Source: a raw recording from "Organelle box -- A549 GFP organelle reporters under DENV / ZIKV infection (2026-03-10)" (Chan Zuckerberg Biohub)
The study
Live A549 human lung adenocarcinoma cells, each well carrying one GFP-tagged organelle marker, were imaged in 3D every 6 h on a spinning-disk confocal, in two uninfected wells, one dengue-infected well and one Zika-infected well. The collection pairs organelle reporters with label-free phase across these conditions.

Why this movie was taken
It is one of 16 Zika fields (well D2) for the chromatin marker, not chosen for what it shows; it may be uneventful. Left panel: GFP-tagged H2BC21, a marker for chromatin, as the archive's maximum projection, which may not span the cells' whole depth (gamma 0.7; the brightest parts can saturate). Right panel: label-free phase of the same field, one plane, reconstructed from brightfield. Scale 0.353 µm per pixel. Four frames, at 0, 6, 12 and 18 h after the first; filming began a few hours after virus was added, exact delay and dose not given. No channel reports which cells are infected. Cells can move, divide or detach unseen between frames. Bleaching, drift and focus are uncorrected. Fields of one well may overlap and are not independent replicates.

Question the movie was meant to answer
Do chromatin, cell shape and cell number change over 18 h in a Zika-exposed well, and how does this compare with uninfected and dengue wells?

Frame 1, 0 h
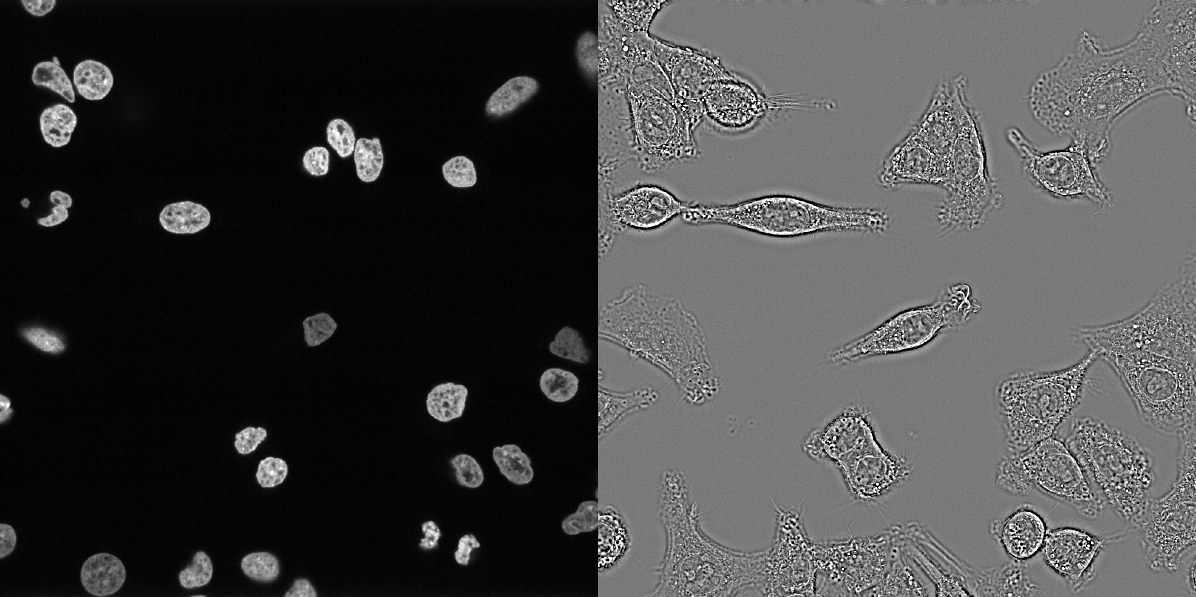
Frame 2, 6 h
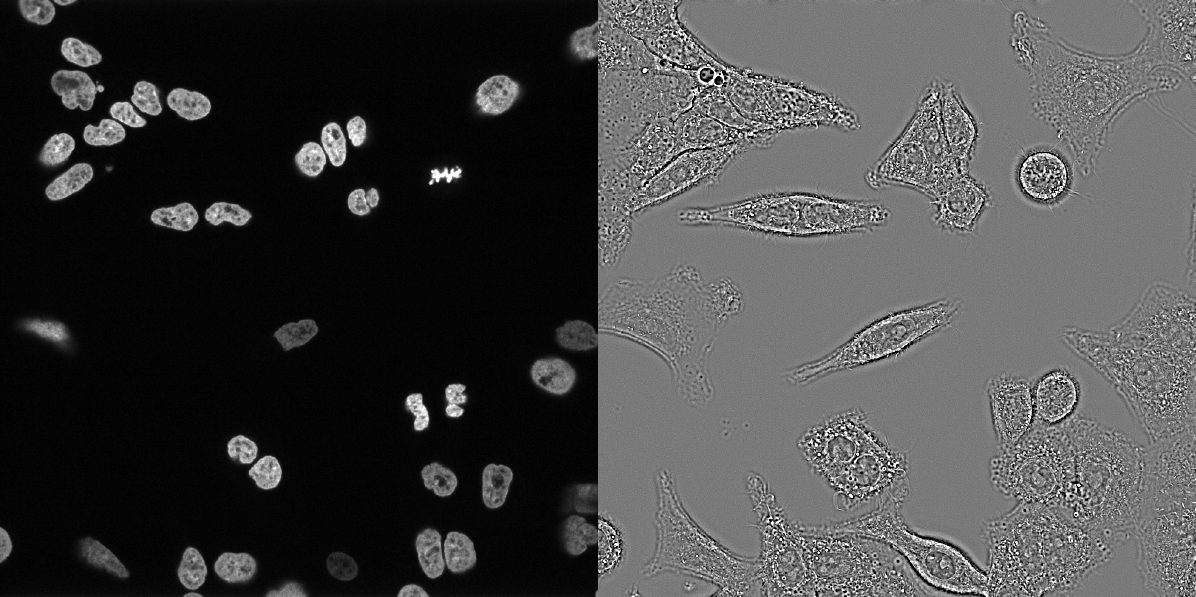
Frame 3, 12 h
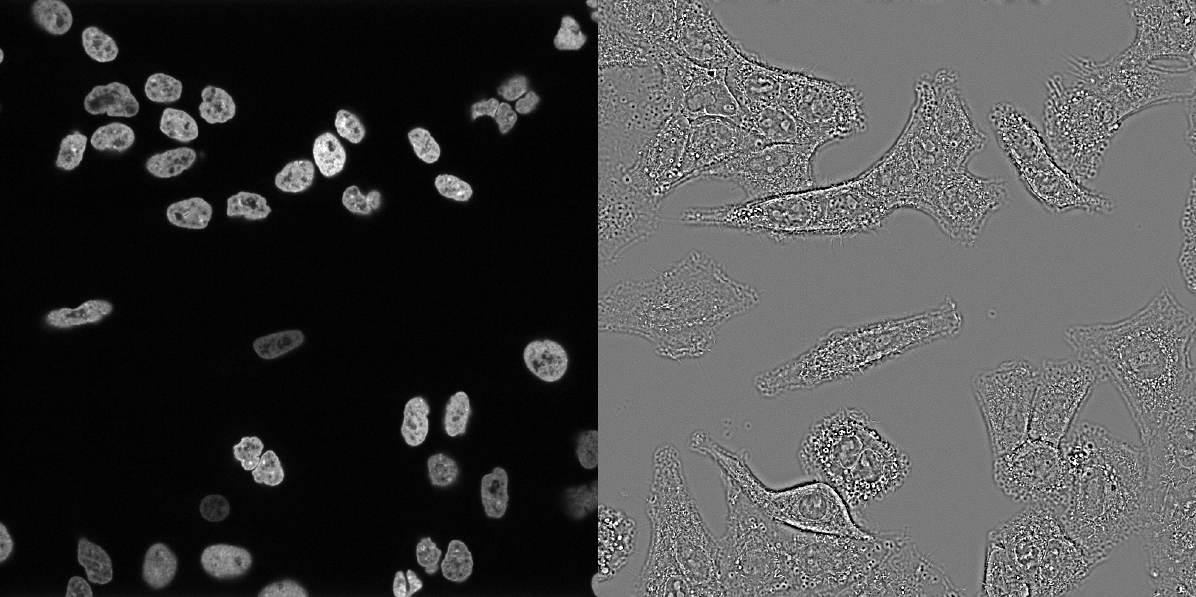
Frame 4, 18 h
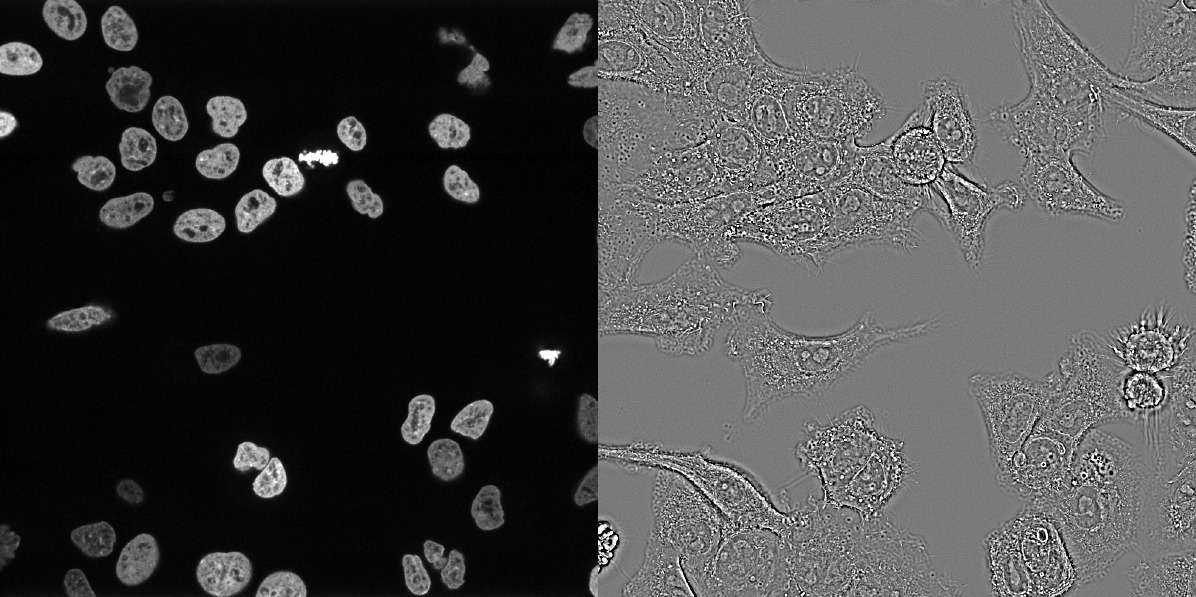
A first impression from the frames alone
One large nucleus becomes about four interphase-textured bodies, then two blurred masses joined by a chromatin strand. Seen: a single large nucleus at 6 h is replaced at 12 h by about four small, irregular, closely apposed bodies of ordinary brightness. At 18 h there are two blurred masses connected by a thin strand. Known: pyknotic apoptotic fragments are usually compact and bright, whereas multipolar mitosis, mitotic slippage or a chromatin bridge can leave several decondensed bodies still joined by DNA. Inference: a failed or multipolar mitosis between 6 and 12 h, followed by separation that stretched a persisting bridge, or by partial re-merging of bodies. Zika can disturb mitosis in other cells, but A549 is chromosomally unstable, and my notes record a similar four-body outcome in an uninfected field, so virus cannot be assigned as the cause.

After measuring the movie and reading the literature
One nucleus replaced by four bodies, division unseen
In one cell of a Zika-exposed lung cancer culture, a large nucleus gives way within 6 hours to four small bodies and later two linked masses, most likely a faulty cell division that was not filmed, and lobed nuclei also follow a division in an uninfected well.

One cell, in one of the fields examined, supports this report. Its division was not filmed, its infection is unknown, and the z-stack is not available, so mechanism and cause remain untested.

What is seen: a large nucleus with about 1.65 times the field's median histone signal at 6 h is replaced at 12 h by four bodies of ordinary interphase brightness, with total signal conserved, about 560 units after 574. Two nearly touch and may be one bilobed nucleus. At 18 h two masses are linked by a strand well above background.

What is inferred: an abnormal mitosis in the 6 h gap. A normal-looking total cannot by itself distinguish division from fragmentation. One pairing of the bodies, across the deepest gap, gives nearly equal halves (272 and 287 units; ratio 0.95), like clear sister nuclei (0.82-0.96), whereas the other pairings give 0.56 and 0.77. With three pairings and a choice made after looking, this is weak support for two daughters with lobed nuclei. Phase suggests two cell regions, but the border is unclear.

By 18 h only 0.47 of the signal remains. None of 11 tracked simple nuclei in the same interval lost more than 15%, but up to 4 of 84 in other movies halved. One daughter may therefore have left, or chromatin may lie outside the projected depth. Projection can also merge or hide lobes and alter the apparent count, and could place one strand over another cell; it is unlikely to create the clear gaps at 12 h. The display gamma was inverted before measuring, and the bodies are not saturated.

Virus is not required. In uninfected1_14, after a metaphase at 6 h, two knobbly nuclei of 438 and 455 units appear, one in joined parts and still tailed at 18 h. Against a perfect match, a lobed nucleus with a small satellite already lay near that position at 0 h, touching the frame edge, so lobulation may have been inherited, and the isolated thin strand was not repeated. A narrow tether is visible in uninfected2_6 (item 58). Its four-body group is better read as two nuclei dividing (459, then 466 units).

The closest paper opened, PMC2289843, filmed H2B-GFP multipolar divisions yielding three or four daughter nuclei without virus. Zika-linked multipolar spindles are reported in HeLa and CHME-5 (PMC5303270). Nothing beyond one further, unfilmed instance is left as new. Minute-scale imaging with the stack and an infection marker would decide.

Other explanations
1) Multipolar mitosis or cytokinesis failure with all bodies in one cell, later re-clustered on a bridge: about 30%. For: four closely grouped bodies. The halved signal speaks against it only weakly, as depth loss halves some simple nuclei (up to 4 of 84). 2) Lobulation or fragmentation without mitosis: about 15%. For: no mitosis seen, total conserved, body 3 has a concave edge facing a granular zone; a crescent nucleus occurs in ZIKV_5 (item 20). Against: separated bodies. 3) Unrelated nuclei replacing or overlapping between frames: about 8%. Strand and neighbour tracks oppose it. 4) Apoptosis: about 2%; bodies dim, cells spread. Virus as cause is a separate question: untested, n=1, no infection readout.

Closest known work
Nearest, PMC2289843 (opened, passages): H2B-GFP time-lapse of multipolar mitoses in HEK293 giving three or four daughter nuclei. Same: marker, several daughter nuclei. Differs: virus-free, mitosis filmed. What is left as new: only a single unfilmed instance in a Zika-exposed A549 well. PMC5303270 (opened, passages): Zika gives supernumerary centriolar foci and multipolar spindles in HeLa and CHME-5, not multipolar spindles in RPE-1; similar with dengue in HeLa; fixed cells, and the passages read do not test A549. PMC3071733 (opened, passages): HK2 multipolar mitoses ending in death, more than two daughters or fusion, under asbestos. PMC13325660 (opened, passages): spontaneous multipolar mitosis, with lagging chromosomes and bridges. PMC2851613 and PMC12940321 (abstracts only): chromatin bridges, nuclear buds. PMC9093132 (abstract only): Zika mitotic catastrophe in neural progenitors.

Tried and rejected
Apoptotic fragments (brightness ordinary). Supply by the neighbouring metaphase cell (its pair tracks to 18 h). Field-wide bleaching as cause of the 18 h loss (medians 347, 367, 366). Halved signal as proof that one daughter left: rejected, since some simple nuclei also halve (up to 4 of 84). Low-solidity fraction as a virus effect: main 0.16-0.23, uninfected 0.12-0.38, no excess and confounded by touching nuclei. uninfected2_6 as a one-to-four control: two nuclei (459 at 0 h) become four bodies (466 at 18 h).

